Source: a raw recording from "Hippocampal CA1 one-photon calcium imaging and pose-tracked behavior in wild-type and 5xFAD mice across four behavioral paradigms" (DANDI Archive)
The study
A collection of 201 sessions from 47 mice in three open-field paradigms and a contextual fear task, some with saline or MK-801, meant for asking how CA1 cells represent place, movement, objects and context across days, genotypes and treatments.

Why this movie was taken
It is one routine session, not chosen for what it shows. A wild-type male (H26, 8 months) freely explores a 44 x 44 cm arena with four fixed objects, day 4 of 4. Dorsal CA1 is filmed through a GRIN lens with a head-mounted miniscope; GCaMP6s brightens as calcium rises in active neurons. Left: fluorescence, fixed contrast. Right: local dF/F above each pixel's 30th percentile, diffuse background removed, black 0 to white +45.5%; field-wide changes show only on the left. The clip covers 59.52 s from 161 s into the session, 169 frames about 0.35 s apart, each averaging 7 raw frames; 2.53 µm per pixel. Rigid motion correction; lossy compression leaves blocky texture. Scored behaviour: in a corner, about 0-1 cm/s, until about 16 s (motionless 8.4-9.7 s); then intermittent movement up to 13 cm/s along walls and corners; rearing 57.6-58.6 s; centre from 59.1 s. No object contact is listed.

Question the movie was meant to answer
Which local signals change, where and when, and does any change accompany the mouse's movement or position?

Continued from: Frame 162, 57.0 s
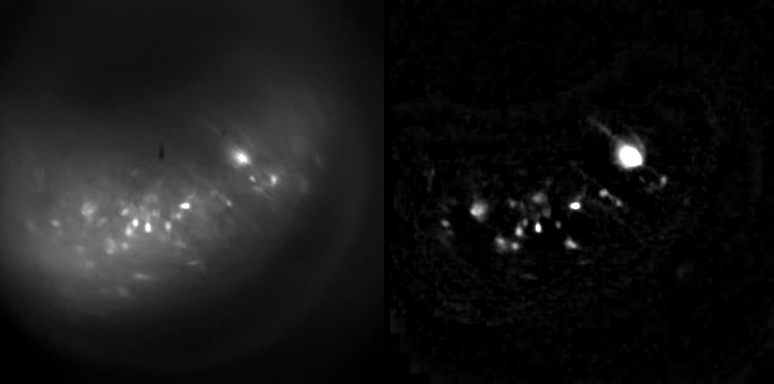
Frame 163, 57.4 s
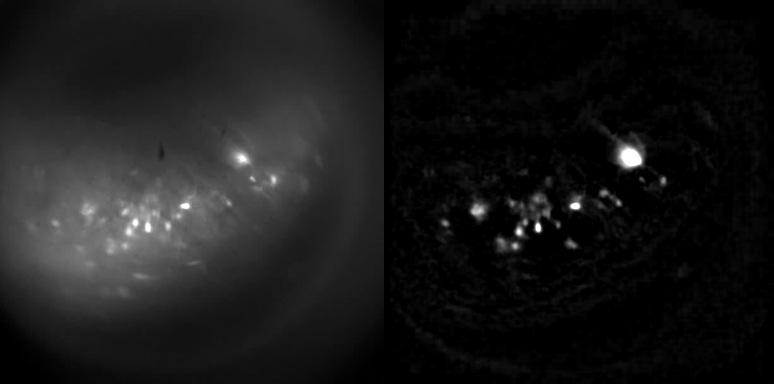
The far-end neuron has passed the height of its burst and begins to recover just before the scored rear starts at 57.6 s. Its soma is still saturated, but the bright area around it has shrunk slightly and its process is dimmer and softer, so calcium is probably already being cleared while the display hides most of the soma's decline. The triangular mid-band cell keeps dimming, and the two small neighbours between them weaken only a little, so cells that rose together again recover at different rates.

No neuron starts a strong new response in this step. Instead raw fluorescence climbs across the whole field, by about a sixth within this step, and the dark margin proportionally far more. Light added there, where no cells are resolved, points to stray light or a change of head posture rather than population firing, although neuropil activity in the tissue cannot be excluded. The glow among the crowded somata gains and fine processes blur at the same time, so they share this doubt. Both long-lit mid-band cells persist.

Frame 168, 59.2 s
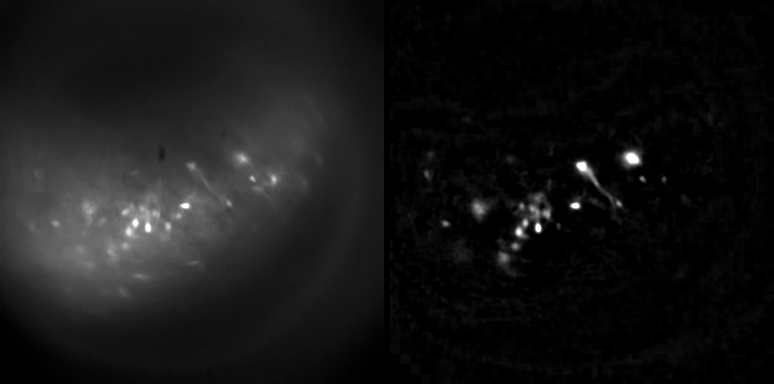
A neuron between mid-band and the far end fires an abrupt, strong burst just as the mouse enters the arena centre. Absent at 58.8 s, by 59.2 s calcium fills a bright soma-like body and a tapering process about 160 µm long, visible in raw fluorescence too. The process ends beside a small cell already lit, so that cell could instead be the soma and the bright body part of its dendrite. The onset brackets centre entry at 59.1 s, a close match to position, but one event cannot separate place tuning from movement, the end of the rear or chance.

During the rear, raw fluorescence peaks near 58 s and then falls, the dark margins changing proportionally most, so this rear-linked signal is probably largely stray light. The far-end neuron keeps recovering: its process fades by about 58.5 s while its soma shrinks yet stays saturated. The triangular mid-band cell also fades. Only a soft patch with a curved tail appears at the crowded end, by 58.1 s, then weakens; it may be an out-of-focus cell or a focus shift as the head rises. Both long-lit mid-band cells persist through rearing and centre entry.

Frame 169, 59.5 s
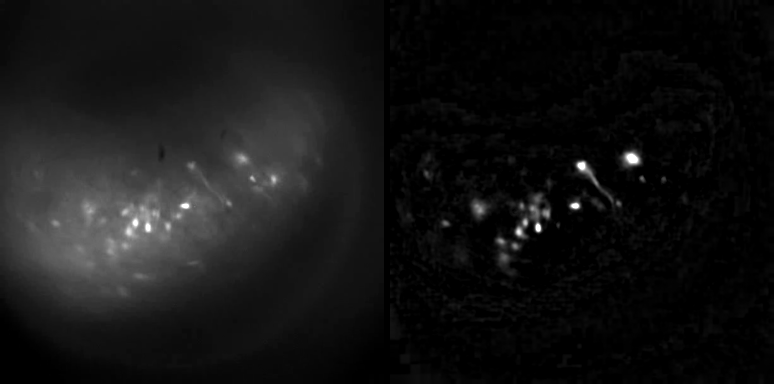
The neuron that fired at centre entry is already recovering, so the burst was probably brief. Its process thins and dims within about 0.35 s while the bright body at its end shrinks only slightly and stays near saturation. This is the same dendrite-first recovery seen in earlier cells. It favours the bright body as the soma and the process as its dendrite, although the small cell at the other end is still lit and overlap in depth remains possible. The mouse has only just entered the centre, so the decay cannot show whether the firing was tied to that place.

At the crowded end, a compact spot strengthens beside the fading soft patch, perhaps a newly active cell or one revealed as the diffuse glow lessens. Raw fluorescence falls across the field, dark margins included, so a change in background is likelier than population-wide silencing. The far-end neuron and the long-lit cell stay bright through this last step.

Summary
CA1 neurons fire when summed excitation overcomes local inhibition. Spikes and bursts admit calcium, which GCaMP6s reports with light that outlasts them. Two kinds of activity appear. Brief bursts change membership throughout: small groups at 1.8-4.6 s, a branching cell around 5.7-6.4 s and separated cells at 12.4-13.1 s during rest; later, staggered bursts often fill dendrites 100-200 µm long (21.3, 26.6, 30.1, 36.5-37.2, 43.2 and 48.5 s). Scattered cells rise nearly together at 52.8-53.1 s as the mouse speeds up along the wall. A far-end neuron bursts from 56.0 s, before the rear, and another at 59.2 s with centre entry. Slower, sustained activity changes once: many steadily visible somata fade during rest, then brighten as movement begins near 16 s, and most stay raised to the end. By 17.7-19.8 s, 15 of 63 resolved somata are clearly brighter and 2 dimmer. Most bursts recover over seconds. No burst recruits the whole visible population.

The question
The movie shows which local signals change, where and when, and one change does accompany movement: the sustained rise of small, mainly mid-band somata at the only rest-to-movement transition. Onsets are staggered and widths stay near 15 µm, so a focus shift explains it poorly. The cells stay raised in later slow stretches (38-42 and 48-52 s), so they follow the switch from rest to exploration, or arousal, more than speed. Field-wide raw fluorescence also goes with speed (r about 0.6 over 2 s bins) and peaks during the rear, but dark margins change with it, so much may be stray light. Brief bursts occur at rest and in motion without clear speed dependence. Possible position links remain candidates: one mid-band site bursts about half a second after corner entry at 21.3 and 43.2 s, and a spindle-shaped cell lights five times, always in a corner at 2 cm/s or less. Which corner is unknown, and single pairings with the rear or centre prove nothing. Repeated transitions and visits are needed.

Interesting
1. The somata that brighten with movement could be interneurons: most parvalbumin and somatostatin cells in CA1 fire more with running and often lack discrete transients (PMC10808551), and the CAG promoter does not restrict GCaMP to pyramidal cells. One soma stays near display saturation from about 24.8 s, a second from about 46 s. The rise is clear, its cause is not: arousal or slow calcium build-up could contribute. An earlier session of this mouse, moving throughout, shows no comparable step. Average many rest-to-run transitions and label cell types.

2. Dendritic calcium usually fades before somatic calcium (4.6, 21.3, 30.5 and 48.9 s). In raw light many dendrites halve in about 0.4-1.4 s and somata in about 1.8-2.5 s, so thin branches probably clear sooner. At 26.6 s, however, the outer dendrite decays about as slowly as its soma and vanishes first only because it is dimmer. Background light limits these estimates; test with two-photon imaging of controlled spike trains.

3. The processes at 0.0 and 59.5 s follow nearly the same track, but their brightest bodies lie at opposite ends. Two neurons may overlap, or one may have had a distal dendritic event. Overlap is likelier; confidence is low. Unmix both sources across the session and trace the structure in a two-photon z-stack.

